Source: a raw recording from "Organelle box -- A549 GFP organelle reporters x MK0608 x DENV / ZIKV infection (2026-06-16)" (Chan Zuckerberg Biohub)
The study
Live human A549 lung adenocarcinoma cells, each well carrying one GFP organelle marker and one mCherry virus reporter, are filmed uninfected or infected, with MK-0608 (an inhibitor of viral genome replication) or its solvent DMSO.

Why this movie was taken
It is one of 16 fields of the Zika virus plus MK-0608 (30 µM) condition; companion wells are uninfected with DMSO, uninfected with MK-0608, and Zika with DMSO. Nobody chose it for what it shows. Top left: GFP-SEC61B (endoplasmic reticulum), maximum projection that may not span the cells' depth. Top right: label-free phase, one plane. Bottom left: mCherry pAL17, a ZIKV translocation sensor; from general knowledge, not the record, such sensors are ER-anchored and move into the nucleus once cut by the viral protease. Bottom right: merge, GFP green, mCherry magenta. Only 4 frames, at 0, 6, 12 and 18 h after the first; filming began a few hours after virus addition, dose not given. 0.353 µm per pixel; gamma 0.7, fixed contrast, bright parts can saturate; no bleaching, drift or focus correction. Cells can move, divide or detach unseen between frames.

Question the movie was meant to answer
In Zika-exposed cells given MK-0608, do the sensor's location, the ER marker or the cells change over 18 h, and how does this compare with the other conditions?

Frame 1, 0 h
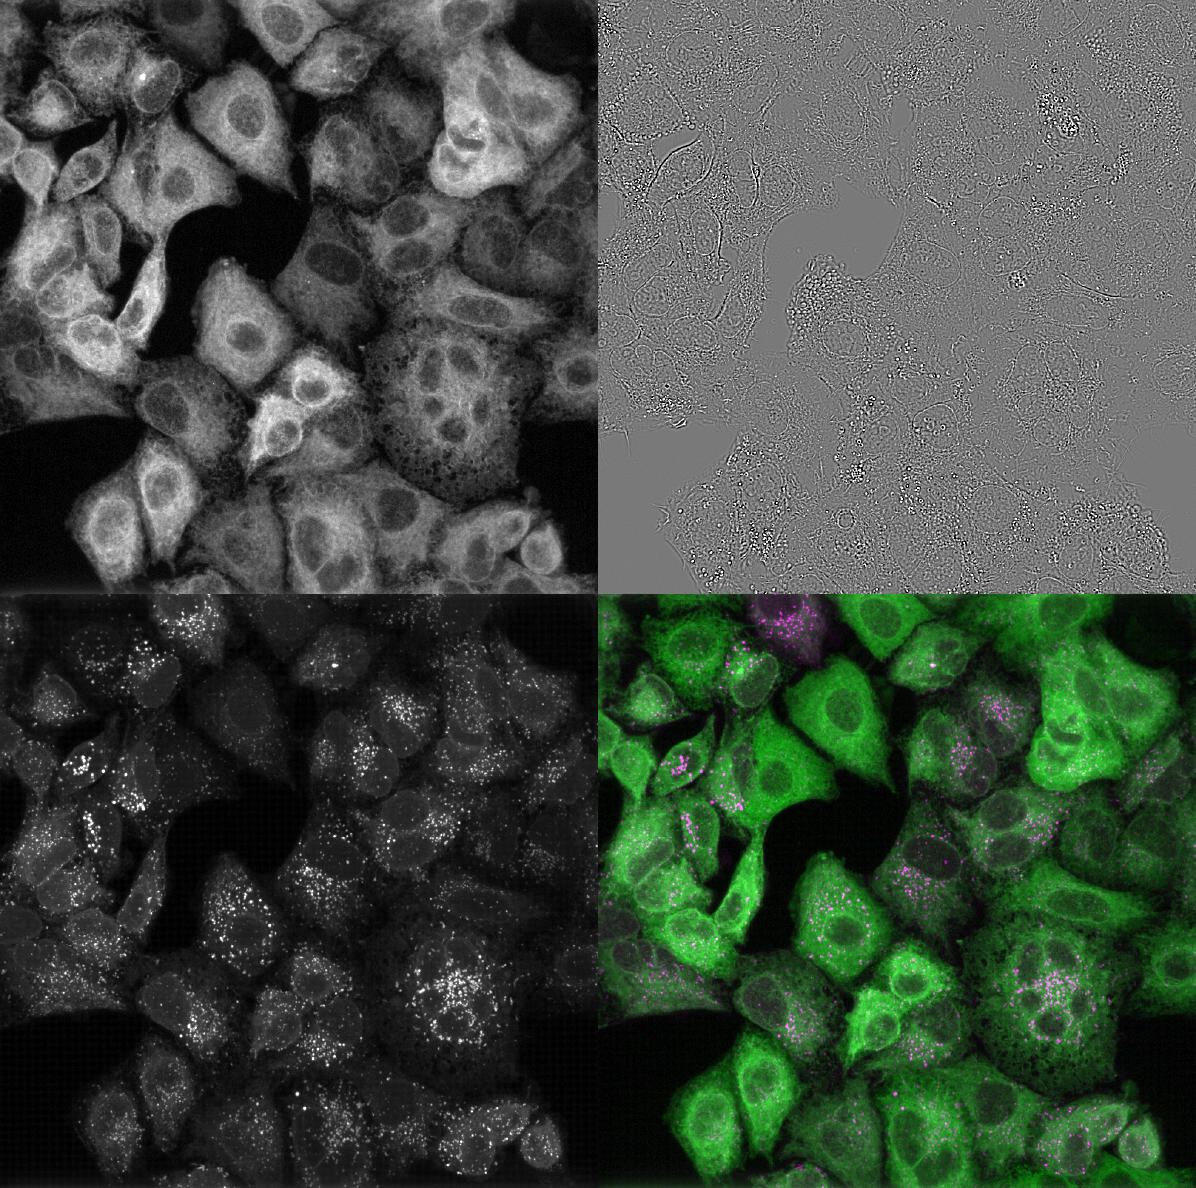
These A549 lung epithelial cells carry the compartment Zika would use: the ER, marked by SEC61B, a subunit of the channel that threads new proteins into the membrane. After entry, flavivirus RNA is translated there into a polyprotein that NS2B-NS3 protease helps cut, and the viral polymerase then copies the genome in remodelled ER membranes. MK-0608, a nucleoside analogue, should block that copying, though incoming genomes could still be translated briefly. The sensor should therefore stay outside nuclei unless enough protease accumulates to release it.

At this early point the cells look largely intact. They lie spread in a patchy monolayer, with SEC61B forming a fine network continuous with the nuclear envelope and no obvious ER collapse. SEC61B level varies among cells, probably from uneven expression. One giant cell holds about five nuclei and a vacuole-riddled margin; such cells occur in A549 cultures, so it need not reflect infection.

The sensor is not clearly nuclear in any cell. Its fainter pool follows the ER and outlines nuclear envelopes, as expected of an uncut, ER-anchored protein. The brighter part sits in puncta, often clustered near nuclei; these are possibly lysosomes, where mCherry keeps fluorescing (PMC3931630). Absent translocation cannot yet separate drug action from early or missed infection.

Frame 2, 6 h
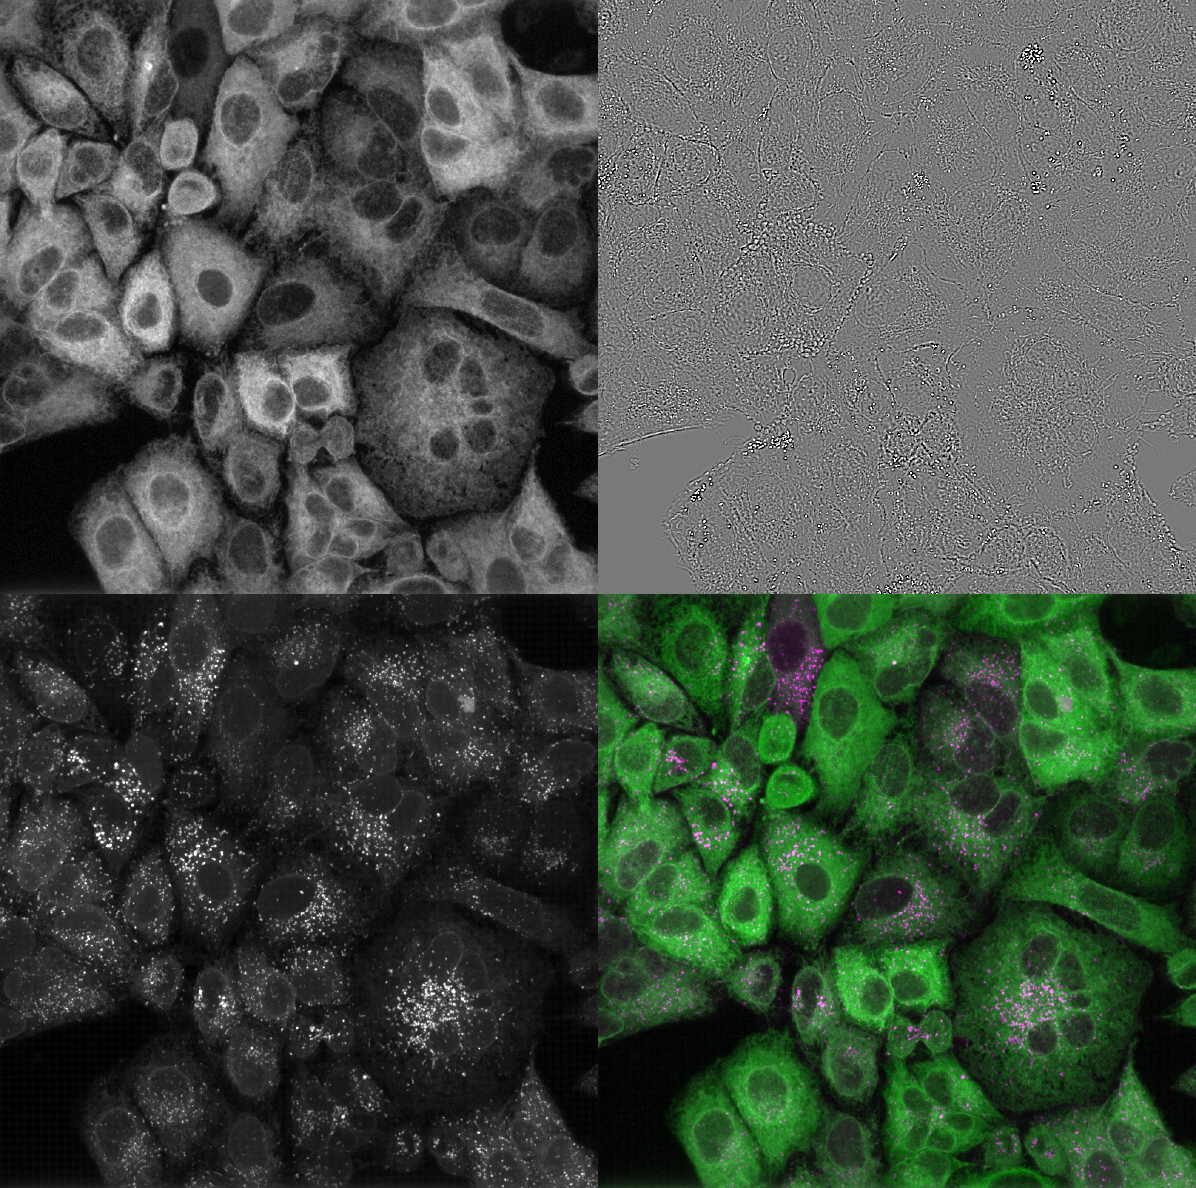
The cells are still behaving like a living, growing culture: over 6 h they spread and crawl into the central gap and close it, while the lower-left gap stays open. The dark area at the upper right edge is not bare; label-free contrast shows it occupied, so its cells probably express neither reporter and cannot report infection. Several small, compact pairs now appear, including two touching dim cells beside the giant cell; these are probably recent daughters, though no division was caught. Below them, a cluster of unevenly sized nuclei could be a multinucleate cell or crowded small ones.

SEC61B still forms a fine network joined to clear nuclear envelopes, so any ER remodelling is below what this view resolves. The giant cell has fewer margin vacuoles, and its sensor puncta stay clustered among its nuclei, as before.

The sensor remains on ER and in puncta, without clear nuclear filling. One upper-right cell gains a compact, bright clump about 5-6 µm across beside its nucleus; uninfected cells carry similar clumps, so it is probably aggregated sensor. Protease activity stays undetected, but this says little about MK-0608: in a solvent-treated Zika field few nuclei have filled by now either. There, however, SEC61B already gathers in compact masses, so the quiet ER here is the better hint that the drug is slowing infection.

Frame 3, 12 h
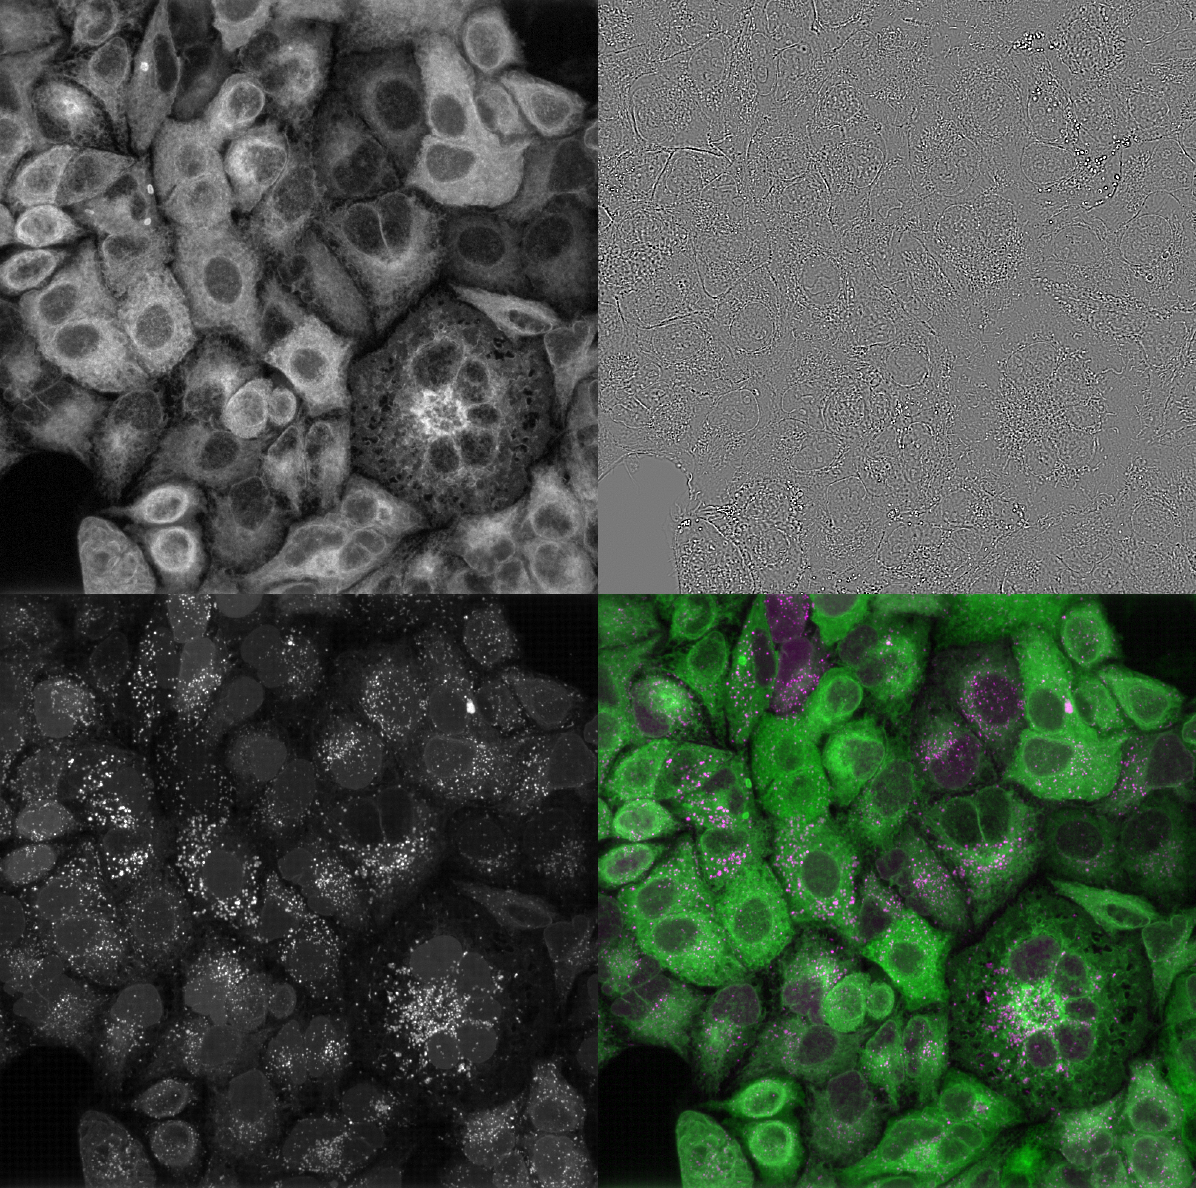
Zika protease now appears active in some cells despite MK-0608. Sensor signal newly fills a minority of nuclei as smooth, still weak discs, including those of the giant cell, which were dark or merely outlined at 6 h; about a fifth of measurable nuclei now outshine their cytoplasm, against about one in twenty before. The likely sequence is translation of the viral polyprotein, cleavage of the sensor by NS2B-NS3, and import of its released mCherry fragment. Some nuclei, such as the pair in the binucleate cell above the giant one, remain comparatively dark, arguing against a field-wide brightness change. Sensor puncta persist.

The giant cell's ER has gathered into a bright, coarse mesh among its nuclei while vacuoles reappear toward its margin; several other cells also show brighter SEC61B beside the nucleus. Flaviviruses are known to concentrate ER this way (PMC10754076), but stress could contribute.

This weakens the earlier case for complete block. Replication may be escaping the drug, or incoming genomes may have made enough protease. Drug-induced leakage is unlikely, since sensor stays out of nuclei in two uninfected MK-0608 fields. Conversion is nevertheless weaker than in a solvent-treated Zika field, where most measured nuclei already outshine their cytoplasm and dense SEC61B masses are common, so the drug is probably delaying infection. The monolayer remains largely intact.

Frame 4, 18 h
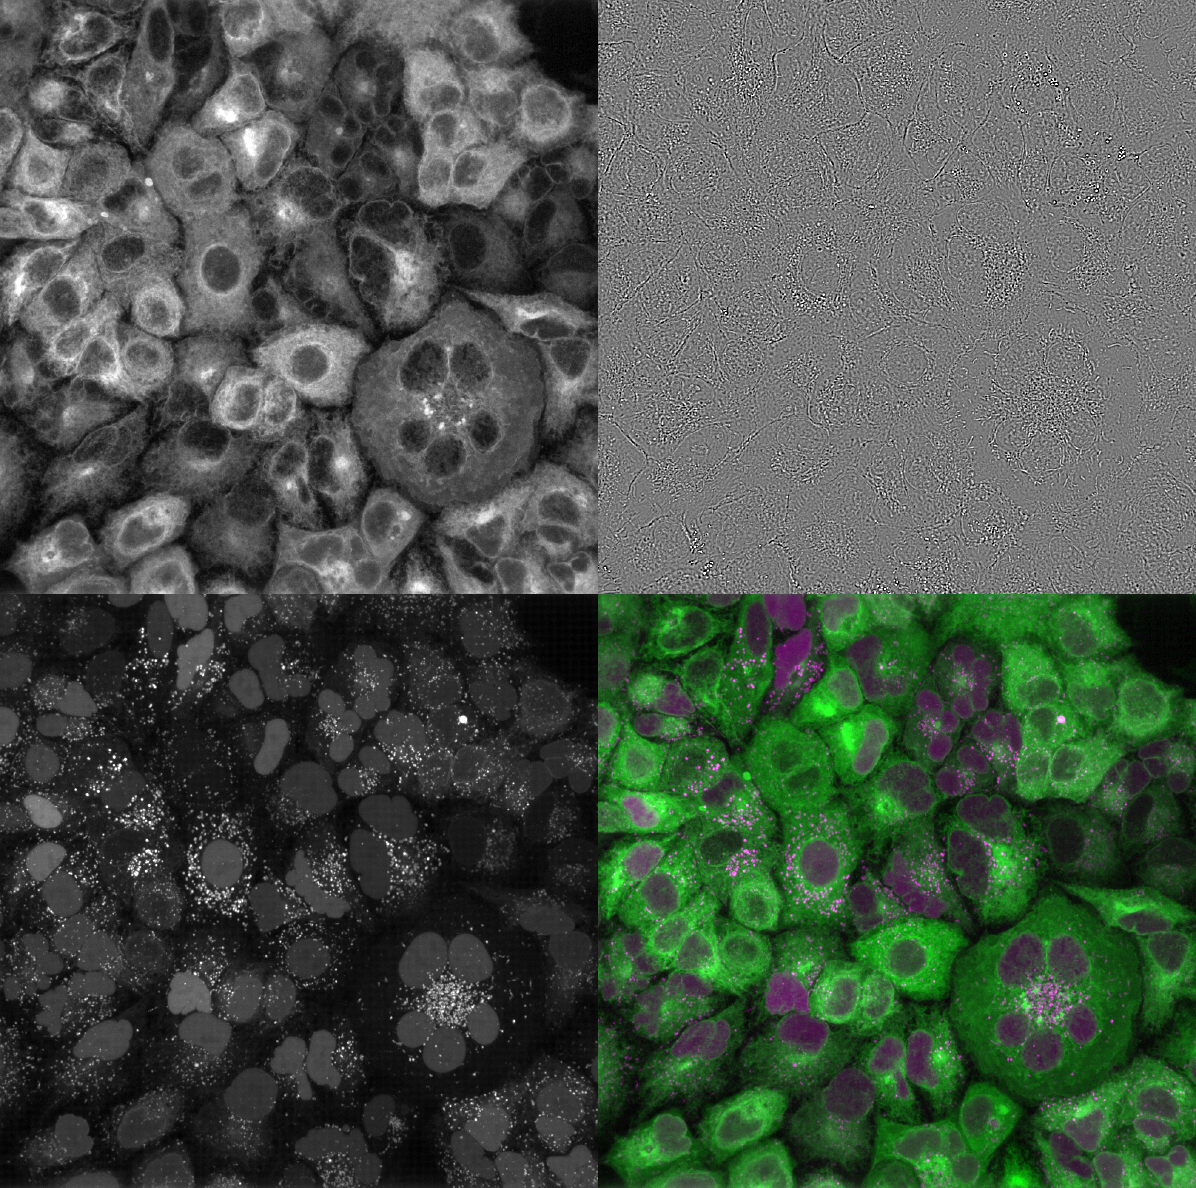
Sensor fragment keeps accumulating in nuclei, now in most cells and more strongly: about 70% of measurable nuclei outshine their cytoplasm. The binucleate cell above the giant one, dark at 12 h, has converted, while its neighbour to the right stays nearly dark, so timing or infection differs between cells. Apart from puncta, the remaining sensor no longer follows the ER, as expected if the anchored pool is being cut. Continued Zika protease activity is the likeliest cause, because two uninfected MK-0608 fields show no such conversion. Rising signal does not prove ongoing genome copying, because persisting protease could keep cutting new sensor.

Many cells now concentrate SEC61B in a compact mass beside the nucleus. In the binucleate cell it sits against an indented nucleus, resembling the perinuclear ER remodelling known in flavivirus infection; in uninfected fields SEC61B becomes more even over the same hours. The giant cell differs: its coarse mesh has given way to a smoother ER with a few central clumps, and its margin vacuoles have gone, although its nuclei are strongly filled. Its 12 h ER change was therefore reversible, perhaps a transient stress.

Cells have closed the lower-left gap and show no widespread lysis. Clustered small nuclei in the upper right may reflect faulty division; uninfected cells also show such clusters, so they need not be viral.

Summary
Zika RNA is translated at the ER into a polyprotein that NS2B-NS3 protease helps cut. MK-0608 should stop copying of the viral genome but not the first translation of incoming genomes. At 0 and 6 h, A549 cells kept a fine SEC61B network and non-nuclear sensor, partly on the ER and partly in puncta that are possibly lysosomes, while the cells spread into gaps. By 12 h a minority of nuclei had weakly filled with sensor fragment, and by 18 h most had, more strongly, including all five nuclei of the giant cell, while the ER-bound pool faded. Viral cleavage followed by nuclear import is the likeliest cause. SEC61B also gathered beside nuclei in some cells by 12 h and in more by 18 h, resembling flavivirus ER remodelling, although stress could contribute. The giant cell's coarse ER mesh at 12 h had largely relaxed by 18 h, despite its filled nuclei. The monolayer became closed and denser, without widespread lysis.

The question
Within this field, the sensor's location clearly changes: non-nuclear at 0 and 6 h, brighter than cytoplasm in about a fifth of measurable nuclei at 12 h and about 70% at 18 h. The ER marker becomes more perinuclear in many cells, mainly at 18 h, while the cells crowd together and survive as a sheet. A second field of this well converts on the same schedule. One uninfected DMSO field and two uninfected MK-0608 fields show neither widespread nuclear filling nor new ER masses, so drug-induced leakage is unlikely. In one Zika field with DMSO, ER masses rise by 6 h, most measured nuclei are brighter than their cytoplasm by 12 h, and both changes are stronger than here. So 30 µM MK-0608 probably delayed infection by about 6 h and weakened it without abolishing protease activity. This rests on one well per condition. In Vero cells, 11 µM almost completely blocked viral antigen (PMC4862633), so the leak here is notable; cell type, dose of virus or time of drug addition could explain it.

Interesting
1. Sensor conversion and ER remodelling do not always coincide. At 18 h the giant cell and a large cell left of centre have filled nuclei but fairly even ER, whereas others carry dense masses against indented nuclei. In the Zika and DMSO field the order looks reversed, with ER masses before most nuclei fill. Limited genome copying under drug may yield protease without building the ER masses. Moderate confidence in the mismatch, low in the cause; stain for NS3 and double-stranded RNA.

2. The giant cell's nuclei surround clustered puncta from 0 h onward, before any conversion, so this layout is not a viral effect detected here. Microtubules from shared centrosomes may organise both. The pattern is clear, the mechanism a guess; label centrosomes and lysosomes, and depolymerise microtubules.

3. Clustered, uneven nuclei appear at 6 h and in more places at 18 h. Uninfected fields show them too, so faulty division, fusion or crowding in this cell line is enough to explain them, though virus or drug could add to it. Low confidence; film every few minutes with nuclear and membrane markers in all four conditions.

